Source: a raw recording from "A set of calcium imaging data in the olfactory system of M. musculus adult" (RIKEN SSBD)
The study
Two-photon GCaMP imaging at several levels of the living adult mouse olfactory system, comparing activity during nasal airflow and during odors at several dilutions. This file belongs to a concentration series that also includes amyl acetate and blank trials.

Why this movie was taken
It is the trial labelled ethyl hexanoate 1:8100 (odor and dilution inferred from the file label). The mouse is tracheotomized, with artificial sniffing, one cycle per 0.6 s (inferred). GCaMP3 reports calcium in mitral/tufted cells of the olfactory bulb, probably their dendrites in glomeruli (inferred). Both panels show the same 509 x 24 µm strip, 0.66 µm per displayed pixel. Top: gray fluorescence, fixed contrast, lightly smoothed. Bottom: dF/F against the mean of 48-53 s, 4 µm blur: black no change, red +30%, yellow +80%, white +150% or more, blue -25%, cyan -50%. There are 207 frames, 0.106 s apart, each the mean of 3 scans, covering 48.0-69.8 s of a 73 s recording. Stimulus times are not recorded; odor onset near 55 s is inferred from sampled trials of the series. Motion and bleaching are not corrected and the detector offset is not subtracted. The recording may be uneventful.

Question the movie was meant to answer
Does calcium in the strip change around the inferred odor time or with the sniff cycle, and if so where, when and in which direction?

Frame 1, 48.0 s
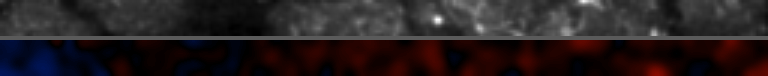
The strip probably crosses several olfactory bulb glomeruli, where axons of olfactory sensory neurons expressing one receptor type synapse onto the apical dendritic tufts of mitral and tufted cells. GCaMP3 in those output cells brightens as calcium enters through glutamate receptors and voltage-gated channels, while periglomerular and other inhibitory neurons limit the drive. The textured patches, roughly 50-100 µm across and parted by dim gaps, fit tufts bundled in separate glomeruli; the small brighter spots could be somata or thick dendrites cut in cross-section.

Because the trachea is opened, artificial sniffs alone draw air through the nose. In other work, airflow by itself can activate sensory neurons, partly through their mechanosensitivity, so sniff-locked calcium may precede any odor. Dilute ethyl hexanoate should then recruit only glomeruli whose receptors bind it well, and may suppress others through inhibition.

At this moment, about 7 s before the inferred odor onset, the dendrites appear to be near rest. GCaMP3 sits slightly above its baseline mean across much of the middle and the far side of the strip, and modestly below it in the glomerulus at the opposite end. That opposition could reflect different sniff phases or ongoing activity, but one frame cannot separate these from noise or tissue movement.

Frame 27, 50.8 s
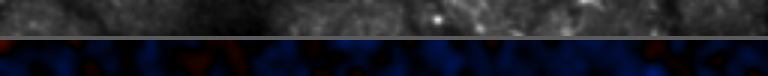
Before the inferred odor onset, the mitral/tufted tufts already follow the artificial sniff. GCaMP3 in the far-side glomerulus swings between about -10% and +12% and peaks near 49.2, 49.8 and 50.3 s, one sniff period apart; a patch within it briefly reaches about +20% at 50.3 s. The glomeruli in between rise weakly with it, while the end glomerulus tends to move the other way, dipping at 49.8 s as the far side peaks.

In other work, sensory axons and bulb output cells lock to the sniff without odor, partly because sensory neurons sense moving air (PMC7378796). Airflow-driven receptor input arriving about half a cycle apart in the end and far-side glomeruli is therefore the likely cause, with local inhibition perhaps helping to curtail each rise. A blank trial of the same strip shows the same opposition, so it needs no odor. The tissue outlines hold their positions and the changes follow glomerular borders, which argues against sideways movement; axial movement paced by the sniff could still add a little.

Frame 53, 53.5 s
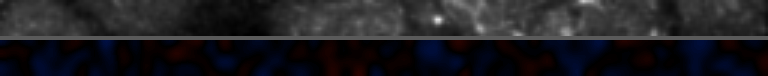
The mitral/tufted dendrites keep cycling with the sniff, with no sustained response before the inferred odor onset. GCaMP3 in the far-side glomerulus peaks at +4 to +7% near 51.5, 52.1, 52.8 and 53.4 s and falls to about -6% between. The end glomerulus does the reverse, peaking near 51.2, 51.9 and 52.5 s and again weakly at 53.1 s, so the two alternate about half a sniff apart in almost every cycle.

Each swing is small and single frames look like flicker, but the alternation recurs at the 0.6 s sniff period, which spontaneous bursts would not do. Different receptor types probably receive airflow drive at different phases, or the end glomerulus is inhibited when the others are excited. The middle glomeruli join the far-side phase more weakly. Sniff-paced axial movement would share this period, so timing alone cannot separate it from synaptic drive.

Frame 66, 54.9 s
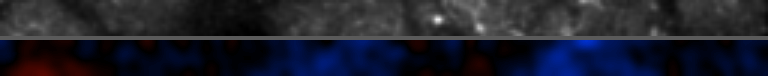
Odor-evoked calcium is still absent in the mitral/tufted dendrites just before the inferred onset; the tufts continue their airflow rhythm. GCaMP3 in the far-side glomerulus troughs at about -8% at 53.7, 54.3 and 54.9 s and peaks at +4 to +5% between, while the end glomerulus peaks slightly, by up to +6%, near each trough. The middle glomerulus dips with the far side, to about -6%.

The recovery from -8 to +5% between 53.7 and 53.9 s is a rise, which calcium entry can produce quickly, so it does not demand moving tissue. A bright soma or dendrite dims at the same phase, which either cause could give. Controls favour calcium: in strong amyl acetate trials of this strip the sniff ripple almost vanishes from the middle glomerulus after its response, from about 2% to 0.1%, while other glomeruli keep cycling. Shared movement would not spare one glomerulus. A small axial component remains possible.

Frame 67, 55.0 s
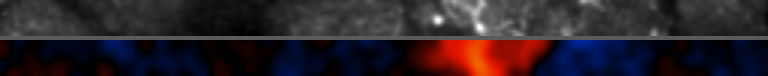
The mitral/tufted dendrites of one glomerulus have abruptly taken up calcium, the first change clearly above the sniff rhythm. Within about 0.1 s, GCaMP3 rises from baseline to an average of about +24% across roughly 70 µm, reaching +35 to +50% along its brightest processes. These processes brighten in place, the rise ends sharply at the neighbouring far-side glomerulus, and the other glomeruli stay near or slightly below baseline. Moving tissue would not readily produce this.

The timing matches the inferred odor onset, so ethyl hexanoate has probably reached sensory neurons whose receptor binds it well even at this dilution. Their converging axons would release glutamate together, opening receptors and then voltage-gated calcium channels throughout the tuft. The blank trial has no such step at this time, which makes an airflow-driven burst unlikely, though a single frame cannot exclude a spontaneous one. The neighbour was already at its sniff trough at 54.9 s, so its dip is no evidence of new lateral inhibition.

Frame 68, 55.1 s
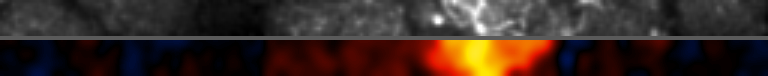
The tuft of this one glomerulus keeps gaining calcium. GCaMP3 in its core doubles from about +36% to +73%, with the brightest processes near +90%, and its far-side flank climbs from about +16% to +38%. The active width grows from about 70 to 90 µm as the weaker flank joins, still inside the glomerulus and stopping at the neighbour. Shared sensory input probably still drives these dendrites; in other work, glutamate spillover, gap junctions and external tufted cells help to recruit a whole tuft together. GCaMP3 also reports with a delay, so some of this climb may reflect calcium that entered earlier.

A second, larger rise in the same processes makes a motion artifact still less likely, though a spontaneous burst is not excluded. The far-side neighbour has returned to near baseline, so its dip was not sustained inhibition. The middle glomerulus on the other side goes from about -7% at 54.9 s to +7%, a steep climb whose level is not yet beyond the sniff rhythm, so its recruitment is unproven.

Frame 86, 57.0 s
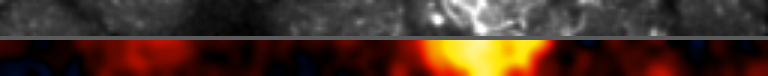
The responding glomerulus now holds its calcium high for about 2 s, renewed with each artificial sniff. GCaMP3 in the tuft core peaks at +83% at 55.2 s, then at +104 to +110% at 55.7, 56.4 and 56.9 s, falling to about +70% between. These peaks coincide with the far-side neighbour's airflow peaks, so each sniff probably brings a fresh odor pulse to the sensory axons. The core's ripple is now several times its pre-odor size while its brightness has only about doubled, so movement alone cannot explain it.

The middle glomerulus also responds, but briefly: it peaks at about +13, +19 and +10% on the first three sniffs and is back at baseline by 56.7 s. Receptor adaptation or fast inhibition could end it. In strong amyl acetate trials the same glomerulus gives a large burst of similar brevity.

The far-side neighbour keeps its pre-odor swings, so nothing points to new lateral inhibition there. The glomerulus next to the end one starts to rise at about 55.7 s and reaches +15 to +16% on its latest sniff peaks, a slower and weaker response.

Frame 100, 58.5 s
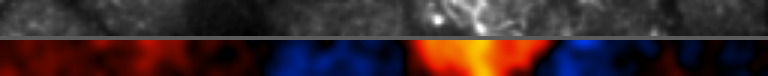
The responding glomerulus still holds its calcium well above baseline about 3.5 s after onset, though each sniff now adds slightly less. GCaMP3 in the tuft core peaks at +98% at 57.5 s and +91% at 58.2 s, and its troughs sink from +69% to +59% by 58.5 s. Averaged over whole sniffs, it has slipped from about +89% to below +80%. Receptor adaptation, presynaptic inhibition of sensory terminals or falling odor could each cause this mild decline; the low value at 58.5 s itself is an ordinary trough between sniffs.

The glomerulus next to the end one builds with successive sniffs, peaking at about +15% at 57.8 s and +21% at 58.2 s, with troughs that also climb. This gradual summation suggests a weaker, slower odor response, perhaps from lower-affinity receptors.

The middle glomerulus has moved from its brief excitation to about 4% below its starting level, averaged over sniffs. That is close to its earlier fluctuations, so suppression is only hinted at. The far-side neighbour simply cycles with the airflow, down to -8% at 57.9 and 58.5 s.

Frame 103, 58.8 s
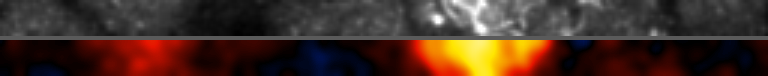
The responding glomerulus regains its calcium signal within about 0.2 s, as the next sniff refills the dendrites. GCaMP3 in the tuft core climbs from about +59% at 58.5 s to +89% at 58.7 s, then levels off, while the active borders hold. The rebound arrives one sniff period after the previous peak, and its height is little below that one, so odor drive continues with at most a mild decline.

The far-side neighbour rises in the same phase, from about -7% to +4%, as it did before odor. Both probably follow the same sniff, one driven by odor and the other by airflow. The neighbour's quick return also argues against steady lateral inhibition. Axial movement could add slightly to both swings, but it would have to be much larger than before odor to supply the tuft's.

The glomerulus next to the end one climbs from about +12% to +19-20% even as the end glomerulus falls from +9 to +2%, in keeping with its own, weaker odor response.

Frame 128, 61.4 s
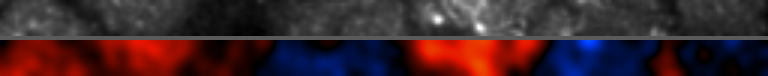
The mitral/tufted dendrites of the responding glomerulus sustain their calcium for almost 6 s, then begin to lose it, probably as sensory input weakens. GCaMP3 in the tuft core keeps peaking at +86 to +90% on every sniff until 60.5 s, with troughs near +55%, so the earlier decline had levelled off. The next peak, at 61.1 s, reaches only +68%, and by 61.4 s the core is at +48%. Odor ending, receptor adaptation or presynaptic inhibition could each reduce the drive. Sniff-paced swings in the far-side neighbour, about 5% either side of its mean, are too small to account for this loss.

The glomerulus next to the end one still gains with each sniff, peaking at +22% around 59.4-60.1 s and +27% at 60.6 s, so its weaker response is not declining in parallel. Slowly facilitating glutamate input to mitral/tufted tufts is known in other work (PMC8059884) and would fit.

The end glomerulus reaches about +15% at 61.4 s, above its previous sniff peaks of +5 to +9%. A small rise of the end glomerulus also occurs without odor in the blank trial, so it need not be an odor response.

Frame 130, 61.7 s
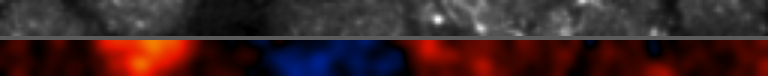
The mitral/tufted dendrites of the responding glomerulus now lose most of their remaining calcium signal, so their odor drive has probably largely stopped. GCaMP3 in the tuft core falls from about +48% to +14% within 0.3 s, including along its bright processes. A sniff peak was due here, 0.6 s after that at 61.1 s, and the far-side neighbour does rise, from -6 to +6%, so air is still being drawn; the odor-driven part of the cycle is what is missing. Ending odor delivery is the simplest reading, with adaptation or presynaptic inhibition as alternatives, and calcium clearance then outpacing entry.

The glomerulus next to the end one does the reverse, climbing from about +18% to +32% on average, and to about +40% in its core with spots above +50%, its strongest level so far. This is a larger step than any single sniff added before, and it coincides with the main tuft's loss. An off-response or release from inhibition is therefore plausible, alongside a late peak of its own slow input. The middle glomerulus stays about 5-8% below baseline.

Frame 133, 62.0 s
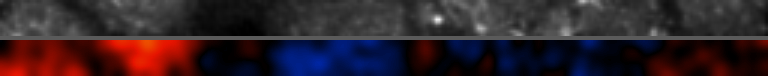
The mitral/tufted dendrites of the main responding glomerulus have now shed essentially all their odor-evoked calcium signal, about 7 s after onset. GCaMP3 in the tuft core falls smoothly from +14% to about +1% at 61.9 s and -2% at 62.0 s, passing straight through a phase at which the far-side neighbour peaks at +8%. Without renewed receptor drive, pumps and exchangers would clear the remaining calcium; the loss of more than half the signal within 0.3 s shows how quickly calcium and GCaMP3 recover here. The value just below baseline is within the sniff rhythm and is not yet evidence for inhibition.

The glomerulus next to the end one peaks at about +39% on average and +44% in its core at 61.8 s, then eases to about +24% by 62.0 s as the sniff phase turns. It outlasts the main response, so its dendrites probably receive separate excitation, though one dip cannot show that this is ending. The end glomerulus rises to about +14% in its usual opposite phase. The middle glomerulus sinks to about -10%, its lowest so far, so weak suppression there is possible.

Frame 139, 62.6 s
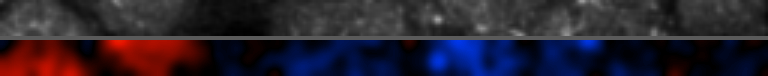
The mitral/tufted dendrites of the main responding glomerulus now go below their pre-odor calcium level, probably because odor drive has given way to less ongoing activity than before. GCaMP3 in the tuft core falls from about -2% at 62.0 s to -7% at 62.1 s and -14% by 62.6 s, reaching about -20% along its formerly brightest processes. The far-side neighbour rises to about +4% at 62.4 s while this tuft keeps falling, so shared movement does not explain the undershoot. The blank trial shows no fall in this tuft at this time. Adapted sensory neurons responding less to airflow, periglomerular inhibition or after-hyperpolarization are candidates; in other work, suppressed mitral/tufted calcium usually goes with reduced glutamate input (PMC8059884). Its bright soma or thick dendrite dims too.

The glomerulus next to the end one falls to about +19% at 62.1 s, rises to +30% at 62.4 s and eases to +15% by 62.6 s, so its excitation continues on the sniff rhythm but past its peak. The end glomerulus cycles oppositely, near +15% at 62.1 and 62.6 s, about one sniff apart.

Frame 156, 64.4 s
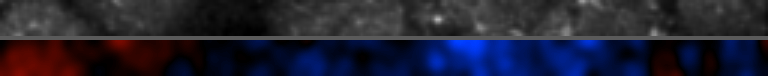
The mitral/tufted dendrites of the glomerulus next to the end one are losing their late calcium signal, so its slower excitation is now fading. GCaMP3 there peaks at about +19% at 62.9 s but only +12% at 63.5 and 64.1 s, and its troughs fall from +15% at 62.7 s to about +4% at 64.4 s. Waning receptor input after odor clearance is plausible, with calcium extrusion outpacing entry.

The peaks come about 0.6 s apart, in step with the far-side neighbour and opposite to the end glomerulus, as they did before odor. The remaining ripple is therefore probably the ordinary airflow rhythm riding on a falling level, perhaps with a small movement component.

The main responding glomerulus settles about 11-14% below baseline, and 15-18% in its core, through both phases, even when its neighbour rises to +7% at 62.9 s. Such steadiness is not what sniff-paced movement would give. Reduced sensory drive or lasting inhibition therefore gains support, but neither is shown directly.

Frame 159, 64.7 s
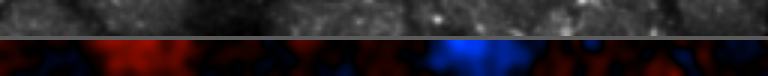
The mitral/tufted dendrites of the main responding glomerulus stay below their pre-odor calcium level while the surrounding tissue recovers, so their depression is clearly specific to that glomerulus. GCaMP3 in the far-side neighbour climbs from about -8% to +2% by 64.7 s, and the middle glomerulus moves from -5% to +2%. The tuft core nevertheless remains near -16%, with its deepest processes near -24%, leaving a dip about 50-60 µm wide centred on the part that had responded most. That match points to an aftereffect of the odor response: adapted sensory input, periglomerular inhibition or after-hyperpolarization could each reduce calcium entry. Local drift or bleaching is less likely but not excluded.

The glomerulus next to the end one rises from about +4% to +13% as the end glomerulus falls from about +9% to +1%. This phase returns 0.6 s after 64.1 s, so it is mostly the airflow rhythm seen before odor. Its peak is no lower than the last, so its excitation is fading slowly rather than finished.

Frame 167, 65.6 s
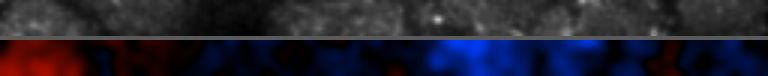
The mitral/tufted dendrites of the glomerulus next to the end one are close to finishing their slow, late response. GCaMP3 there drops from about +13% at 64.7 s to +3% at 65.2 s, reaches only +6% at its next sniff peak near 65.3 s, and is near +3% at 65.6 s. The far-side neighbour returns to baseline at that same 65.4 s peak, so airflow is still cycling and the weaker signal suggests less calcium entry.

The abrupt first drop is mostly the turn of the sniff phase: the end glomerulus rises as the middle and far-side ones dip, and this pattern returns at 65.6 s, one sniff later. The end glomerulus's rise to about +12% then belongs to this alternation and is weak evidence for a new response.

The main responding glomerulus stays about 12% below baseline, and near -16% in its core, in every phase, now for roughly 3 s. Such persistence fits reduced sensory drive or lasting inhibition better than brief after-hyperpolarization.

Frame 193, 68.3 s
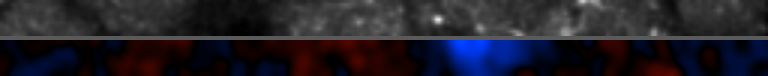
The mitral/tufted dendrites of the main responding glomerulus remain depressed about 6 s after the undershoot formed, while the slower response beside the end glomerulus has sunk into the airflow rhythm. GCaMP3 in the main tuft stays near -12%, and between -14 and -19% in its core, in every phase. At 66.5 and 68.3 s the far-side neighbour is at its sniff peak, about +1%, leaving the deficit confined to about 50-60 µm; the blank trial shows no comparable loss, so bleaching of the whole strip cannot explain it. Long-lasting receptor adaptation or reduced ongoing input is plausible. Extra bleaching of the brightly active tuft, or a local focus shift, could also contribute.

The glomerulus next to the end one varies only between about -2% and +7%, so its late excitation has nearly or fully ended.

The end glomerulus reaches about +8% at 67.4 s, three sniffs after 65.6 s, while the far-side neighbour is at -10%. These two have alternated this way since before the odor, so this is continuing sniff-phased activity rather than a new odor response.

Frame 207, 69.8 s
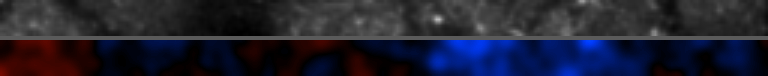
The mitral/tufted dendrites of the main responding glomerulus end the recording still below their pre-odor calcium level, more than 7 s after the undershoot formed. GCaMP3 stays near -12% across the tuft and about -16% in its core, including at 68.9 and 69.6 s when the far-side neighbour is close to baseline. The core looks shallower at 69.6 s, near -11%, but is back at -16% by 69.8 s, so recovery is unproven. Since 63 s its airflow ripple has been little more than half its pre-odor size, a greater loss than the dimming or the far-side neighbour's decrease, as expected if sensory drive itself is reduced. Lasting inhibition, extra bleaching or local focus drift is not excluded.

The glomerulus next to the end one now lies at or slightly below baseline, so its slow excitation has ended.

The far-side neighbour dips to about -10% at 68.7, 69.3 and 69.8 s, each time near a rise of the end glomerulus. These two are still alternating at the sniff period, as they did before odor and in the blank trial, so airflow-locked calcium is the likelier cause and axial movement a smaller contributor.

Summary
Sensory axons sharing one receptor type probably converge on each glomerulus here and excite mitral/tufted tufts, whose GCaMP3 reports the resulting calcium entry. From 48.0 to 54.9 s these tufts cycled with the 0.6 s artificial sniff, about 6% either side of baseline in the far-side glomerulus and half a cycle out of phase in the end one. At 55.0 s one glomerulus, about 90 µm wide, rose abruptly; its core reached +73% by 55.1 s and peaked at +110% at 55.7 s. It held this for almost 6 s, renewed on each sniff and never spreading past its borders. Its last sniff peak came at 61.1 s; calcium reached baseline by 62.0 s and settled about 12% below it, 16% in the core, until 69.8 s. The middle glomerulus answered only the first three sniffs, by up to +19%, and then lay at or slightly below baseline. The glomerulus next to the end one rose slowly from about 55.7 s, jumped to +39% at 61.8 s as the main response collapsed, and returned to baseline by about 67 s. Receptor affinity, adaptation and local inhibition could shape these differences, but none was measured.

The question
The movie answers yes on both counts. Calcium rises at the inferred odor time in one glomerulus strongly, absent at 54.9 s and present at 55.0 s, and in the middle glomerulus briefly. A third rises later and more weakly. The direction reverses in the main tuft from 62.1 s. Signals also follow the sniff: the ripple has the sniff period from the first seconds, and the same glomeruli show the same phases in the blank trial. Movement paced by the sniff could contribute, but two things favour calcium. The main tuft's ripple grew about sixfold during odor while its brightness less than doubled, and in strong amyl acetate trials the ripple almost vanished from the middle glomerulus after its response. The blank shows no step in the main tuft at 55 s, and amyl acetate trials start within about 0.1 s of the same time. With one trial at this dilution and no recorded stimulus times, attribution to ethyl hexanoate is very probable, not proven.

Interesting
1. The main glomerulus stays about 12% below baseline for over 7 s, deepest where it had responded most, and its airflow ripple is nearly halved. Adapted sensory neurons or lasting periglomerular inhibition could reduce ongoing input. I am confident that the deficit is local, but less sure of its cause, since bleaching of the bright tuft or focus drift could contribute. Longer recordings, a calcium-insensitive red label, axonal calcium imaging and GABA receptor block would separate these.

2. The glomerulus next to the end one builds over many sniffs and jumps as the first collapses. This could mean slowly facilitating input, as known for other glomeruli (PMC8059884), or an off-response or release from inhibition; in strong amyl acetate trials the same glomerulus dips slightly during odor and rises after it. I am confident in the late rise, but not in its mechanism. Varying odor duration, with sensory-axon imaging, would test it.

3. The end and far-side glomeruli cycle half a sniff apart without odor. Different phases of airflow-driven input are likely, since sensory and output neurons are known to lock to odorless sniffs (PMC7378796). My confidence in a neural origin is moderate. Stopping or slowing the airflow, or imaging a calcium-insensitive label, would test it directly.

